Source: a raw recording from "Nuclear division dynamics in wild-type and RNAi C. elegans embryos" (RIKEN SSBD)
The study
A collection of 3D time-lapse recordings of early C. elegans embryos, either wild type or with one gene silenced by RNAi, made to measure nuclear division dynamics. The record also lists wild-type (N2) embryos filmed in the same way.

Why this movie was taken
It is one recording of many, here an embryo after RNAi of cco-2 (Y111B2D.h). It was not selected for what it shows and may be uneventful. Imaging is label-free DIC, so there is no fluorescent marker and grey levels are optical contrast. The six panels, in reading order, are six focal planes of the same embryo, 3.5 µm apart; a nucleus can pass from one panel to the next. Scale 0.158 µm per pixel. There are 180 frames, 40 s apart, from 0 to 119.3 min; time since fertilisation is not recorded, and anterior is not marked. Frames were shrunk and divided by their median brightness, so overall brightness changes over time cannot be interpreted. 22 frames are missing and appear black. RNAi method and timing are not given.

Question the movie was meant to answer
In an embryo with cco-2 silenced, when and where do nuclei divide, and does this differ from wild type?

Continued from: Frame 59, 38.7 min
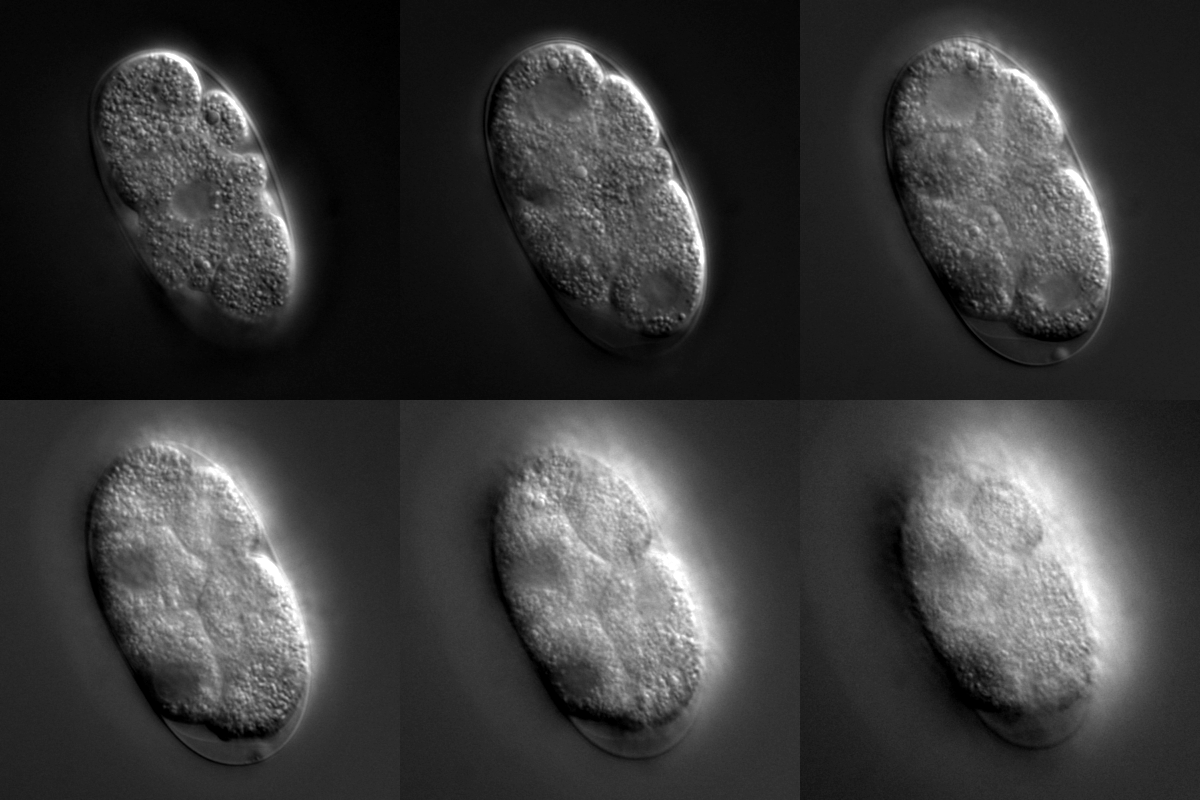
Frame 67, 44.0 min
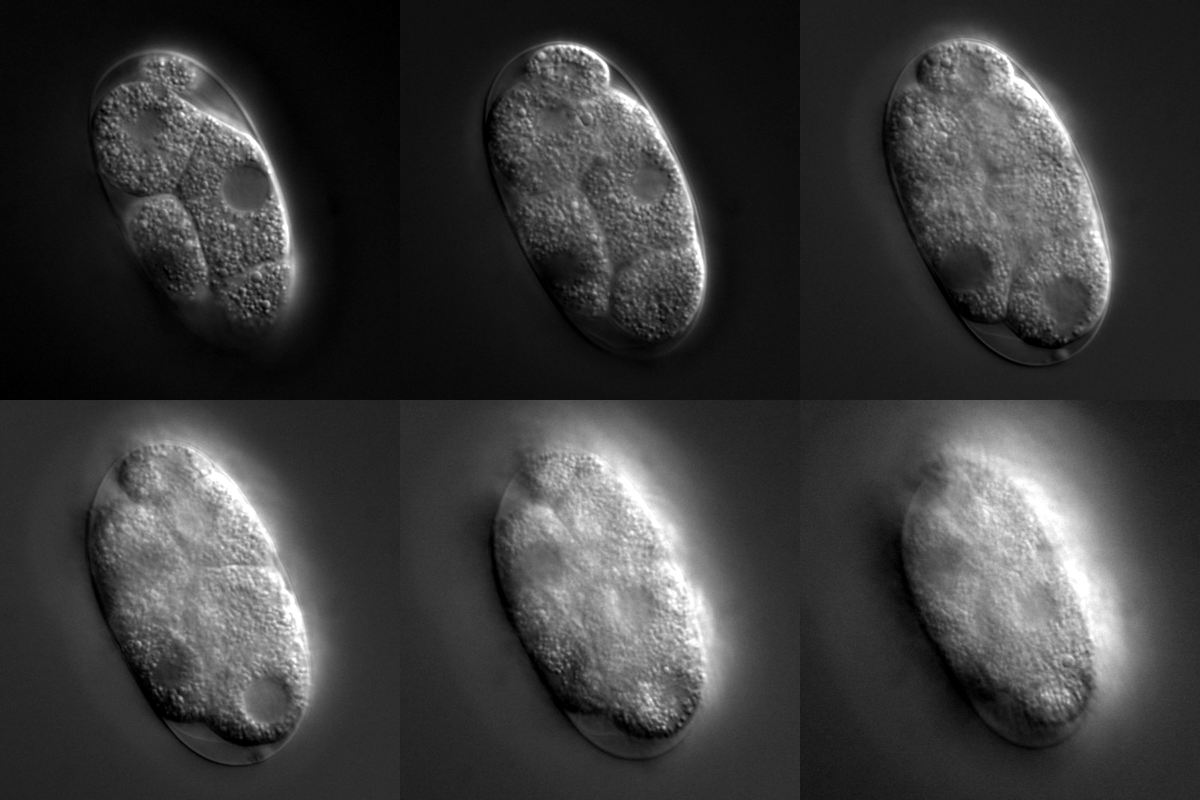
P2 completes the expected AB, EMS, P2 order by dividing unequally, taking the embryo to probably eight cells. Its nuclear area becomes diffuse by 40.7–41.3 min, and by 42.7 min a small cell caps the posterior pole beside a larger dorsal one. These are presumably P3, the germline precursor, and C; in normal embryos PAR polarity drives this asymmetry, but its molecules are invisible here. Cleavage fell between 41.3 and 42.7 min, about 19–20 min after P1's, with no obvious cco-2 slowing.

Meanwhile, the shallow ABp daughter, presumably ABpl, shifts ventrally: its nucleus moves from mid-width toward the ventral flank, and its cytoplasm now overlies the EMS daughters. This resembles the normal rearrangement that follows skewed AB divisions, probably helped by P2's division and changing contacts. A fine boundary separates presumptive E and MS deeper down, where clear areas suggest reforming nuclei. The sharp nuclei of ABpl and the anterior AB cells indicate interphase.

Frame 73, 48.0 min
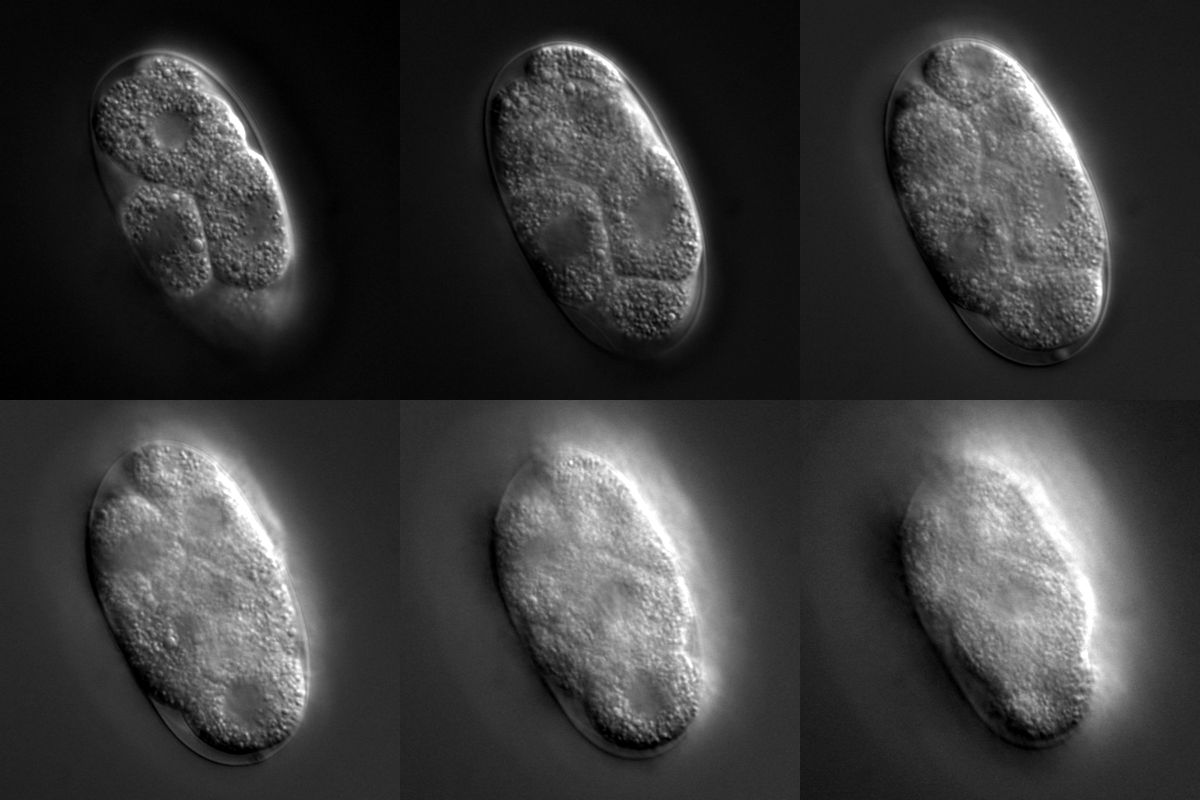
The embryo is repacking its probably eight cells while the AB daughters approach their next mitosis. Presumptive C spreads across the posterior in the upper planes, its nucleus moving toward mid-width, while P3 disappears from the uppermost plane and remains deeper at the pole with a clear nuclear area. ABpl shifts anteriorly, acquiring a broad, straight contact with the anterior cell beneath and beside it. Contact changes and cortical flow probably drive this; in normal embryos similar shifts make the left and right sides differ.

ABpl's crisp nucleus becomes larger and diffuse by 46.7 min, then elongated and poorly bounded at 48.0 min. Nuclei of the anterior AB daughters also lose definition, suggesting late prophase or early envelope breakdown, although depth changes could contribute. No AB furrow is visible. About 15 min since their mothers' envelope breakdown gives no obvious cco-2 slowing.

Presumptive E and MS retain a boundary deeper down, with clear areas on both sides consistent with rebuilt interphase nuclei.

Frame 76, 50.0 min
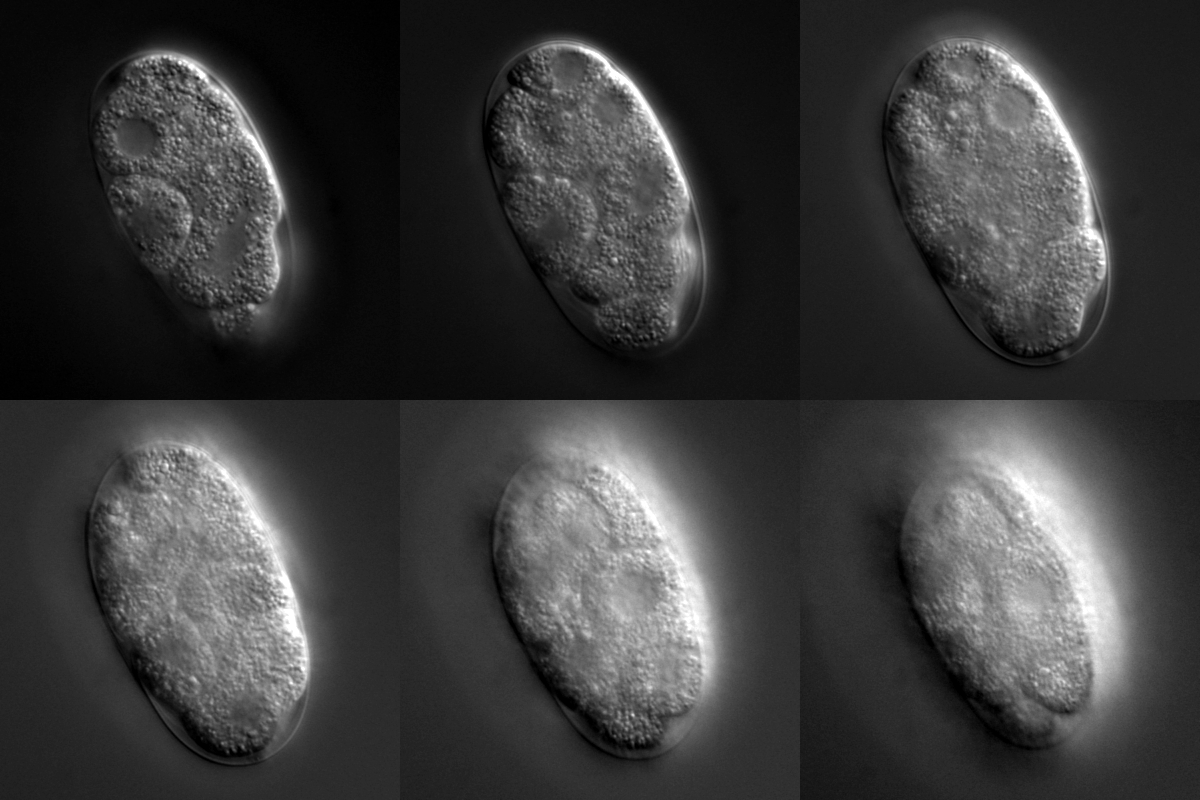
The four AB granddaughters appear to be going through mitosis nearly together, and their elongation is reshaping the embryo. ABpl's nuclear outline is lost and a granule-poor band stretches through it by 49.3–50.0 min, consistent with a spindle in anaphase. The cell lengthens anteriorly, and by 50.0 min its ventral surface is notched, perhaps an early furrow. Its dorsal neighbour changes from straight-sided to sharply rounded, as mitotic cells do when cortical tension rises, while the anterior cells bulge and open new clefts along the ventral flank. No AB furrow can be followed to completion yet.

The other lineages still have intact nuclei. C's disc stays crisp while moving toward the dorsal flank, P3 keeps a clear nucleus at the posterior pole, and two further sharp discs, one near P3 and one deeper, are probably E and MS. These cells are probably being pushed by their dividing neighbours. AB dividing first matches wild type, with no obvious cco-2 delay.

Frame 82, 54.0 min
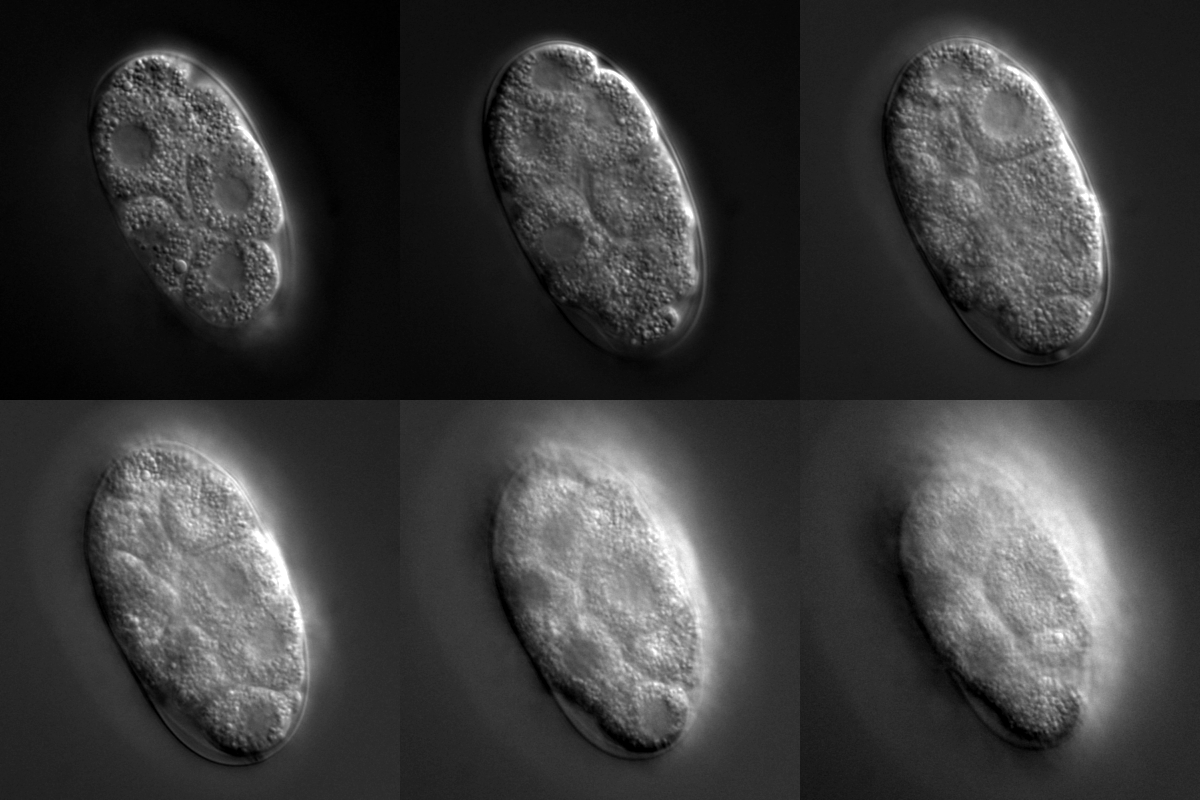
The AB lineage finishes its third round of division, counting AB's own, probably taking the embryo to twelve cells: eight AB descendants plus MS, E, C and P3. ABpl's ventral notch deepens into a cleft from 50.7 min. Two cells with smooth nuclei lie on either side of it by 54.0 min, which confirms the earlier spindle reading. The rounded dorsal neighbour shrinks to a small cap in the upper plane, while a nucleus reforms just below. New boundaries and clear areas appear among the deeper anterior cells, consistent with their division, although not every furrow can be followed.

MS is entering mitosis next. Its deep, mid-ventral disc is crisp until about 53.3 min, then fades by 54.0 min as the cell rounds up and a sharp boundary outlines it, suggesting envelope breakdown and rising cortical tension. Presumptive E keeps a crisp nucleus toward the posterior, as do C and P3.

AB furrowing comes about 16 min after the previous round, and MS leading E resembles wild type, so no cco-2 slowing is obvious.

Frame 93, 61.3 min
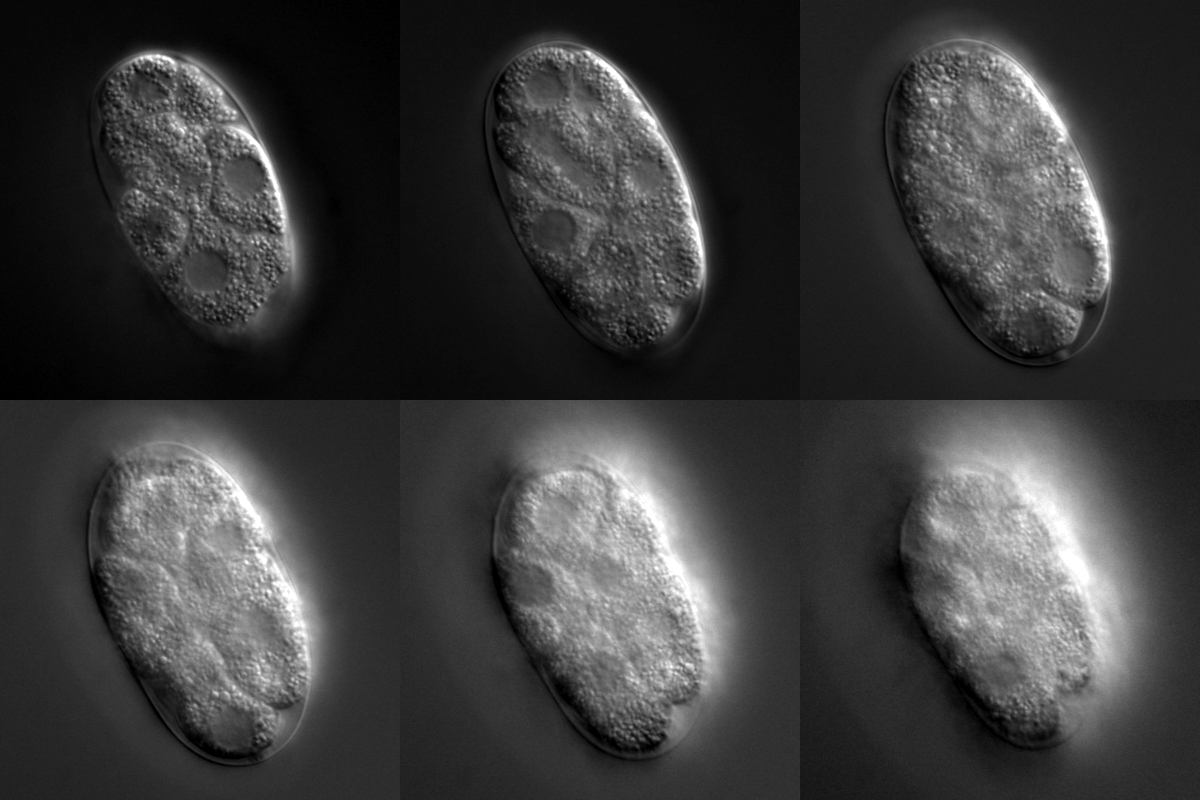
The slower lineages now divide in turn, MS then E then C, while the eight AB cells stay in interphase with crisp nuclei. MS has lost its nucleus by 54.7 min, and a deep notch opens in the mid-ventral surface from about 55 min; a rounded deep cell in front of it, with a nucleus re-forming by 57.3 min, is probably an MS daughter. E, behind the notch, follows: its nucleus swells and elongates at 55.3–56.0 min and is gone by 56.7 min. By 60.0–61.3 min two new nuclei, one beside P3 at the posterior pole and one farther forward on the ventral side, are probably Ep and Ea. In normal embryos too, MS leads E by a few minutes.

C is entering mitosis as the interval ends. Its posterodorsal nucleus enlarges by 59.3–60.0 min, and by 61.3 min an elongated granule-poor zone replaces it, probably the spindle, about 19 min after C's birth. P3 keeps a clear nucleus at the pole. The embryo therefore has about fourteen cells.

The dorsal cap, an anterior AB cell, spreads into a wedge with straight contacts by 57.3 min, and the ventral clefts close by 61.3 min, as expected when cortical tension eases and contacts widen. The order is normal, with no obvious cco-2 slowing.

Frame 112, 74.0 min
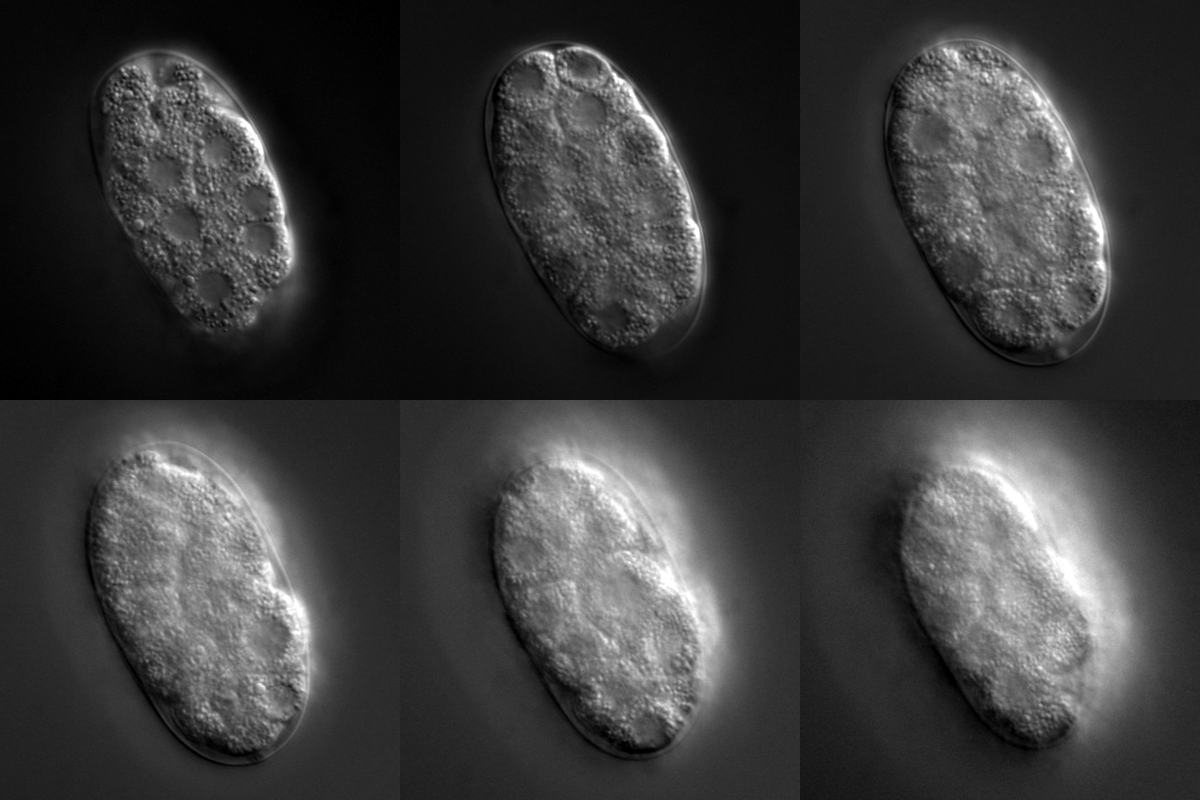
C finishes dividing, then the AB lineage divides almost in unison, and P3 divides last, bringing the embryo to about 24 cells. C's spindle zone gives way to two small posterior nuclei by 64.0–64.7 min, so C cleaved around 62–63 min. The AB nuclei, which occupy the anterior and middle, stay crisp through 65.3 min. They then lose their outlines within about a minute and a half; the anterior cell in the uppermost plane carries an elongated granule-poor spindle zone at 66.7–67.3 min and has cleaved by 68.7 min. Smaller discs fill the region by 72–74 min, consistent with eight AB cells becoming sixteen. The embryo barely grows inside its shell, so each division yields smaller cells and nuclei.

P3's nucleus is lost around 67–68 min. A notch splits the posterior pole at 69.3 min, and by 70.7–72 min two cells lie side by side there, each with a nucleus: probably P4, the germline founder, and D. That is about 27 min after P3's birth. The germline lineage thus keeps the slowest clock, as in normal embryos.

The AB spindles come about 18 min after those of the previous round, against about 16 min before it. Such lengthening is normal and does not by itself show a cco-2 delay.

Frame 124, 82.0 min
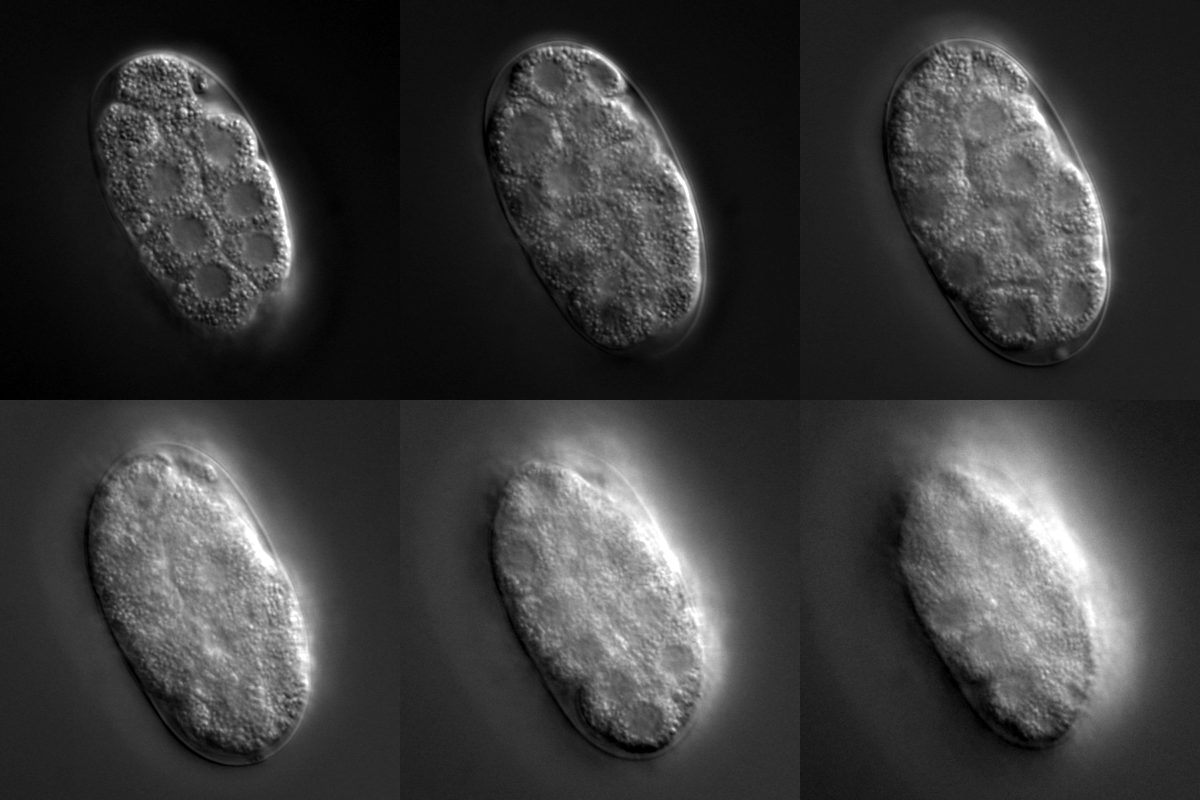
While the AB-derived surface cells rest in interphase, the MS daughters divide and an endodermal cell starts to move inward. The AB nuclei stay crisp and grow clearer through 82.0 min. The two deep ventral nuclei that are probably MSa's and MSp's are lost by about 76 min; rounded borders and a notch on the ventral flank persist to 78 min and then smooth out. This fits MSa and MSp entering mitosis about 21 min after MS did, near the normal 22–24 min cycle [PMC4152275].

The E daughters do not divide. The nucleus that is probably Ea's stays intact, moving about 4 µm from near the ventral surface toward the embryo's middle between 74 and 82 min. In normal embryos Ea and Ep are the first cells to ingress, at about the 26-cell stage [PMC4152275], so gastrulation has probably begun, although neighbours pushing past could displace a nucleus too. Ep's nucleus lies just behind it.

At the posterior pole the cleft between the two presumed P3 daughters closes by 76–78 min, and a transverse cleft deepens in front of them. Their nuclei, and those of the two C cells, remain clear. The pause in AB, about 15 min since its last mitosis, is normal at this stage.

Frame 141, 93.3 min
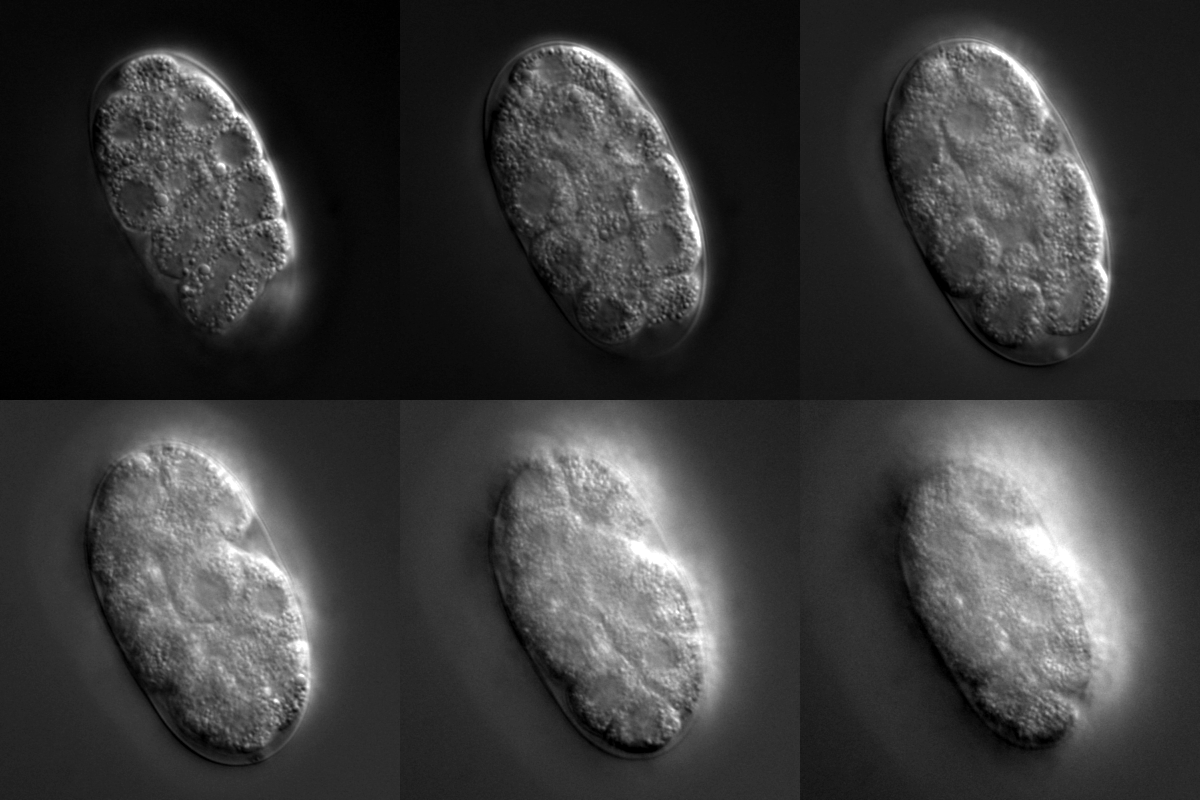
The two C cells divide, and the next AB round then starts at the anterior and middle of the embryo. The nuclei of the posterodorsal C cells swell and elongate by 84.0 min and are gone by 85.3 min; a row of smaller nuclei occupies that region by 88.7 min, probably four C cells, about 24 min after C's own mitosis. Some AB nuclei in the middle fade by 91 min. The large anterior one in the uppermost plane is still a disc at 91.3 min but becomes an elongated granule-poor zone, probably a spindle, by 93.3 min. Other AB nuclei, including a large dorsal one, remain intact, so this round is more staggered than the last. About 25 min separate the two rounds, as AB cycles lengthen.

On the ventral side a cleft deepens from 86.0 min, just in front of the posterior-pole cells. The probable Ea nucleus stays clear throughout and now lies deep in the centre of the embryo. By 93.3 min another cell with its own nucleus lies between it and the ventral surface. Ea has therefore probably ingressed. In normal embryos neighbours close over Ea and Ep, and P4 advances into the gastrulation cleft [PMC3583717]; the cleft's place here fits that, although myosin and membranes cannot be seen.

Nothing clearly indicates a cco-2 delay.

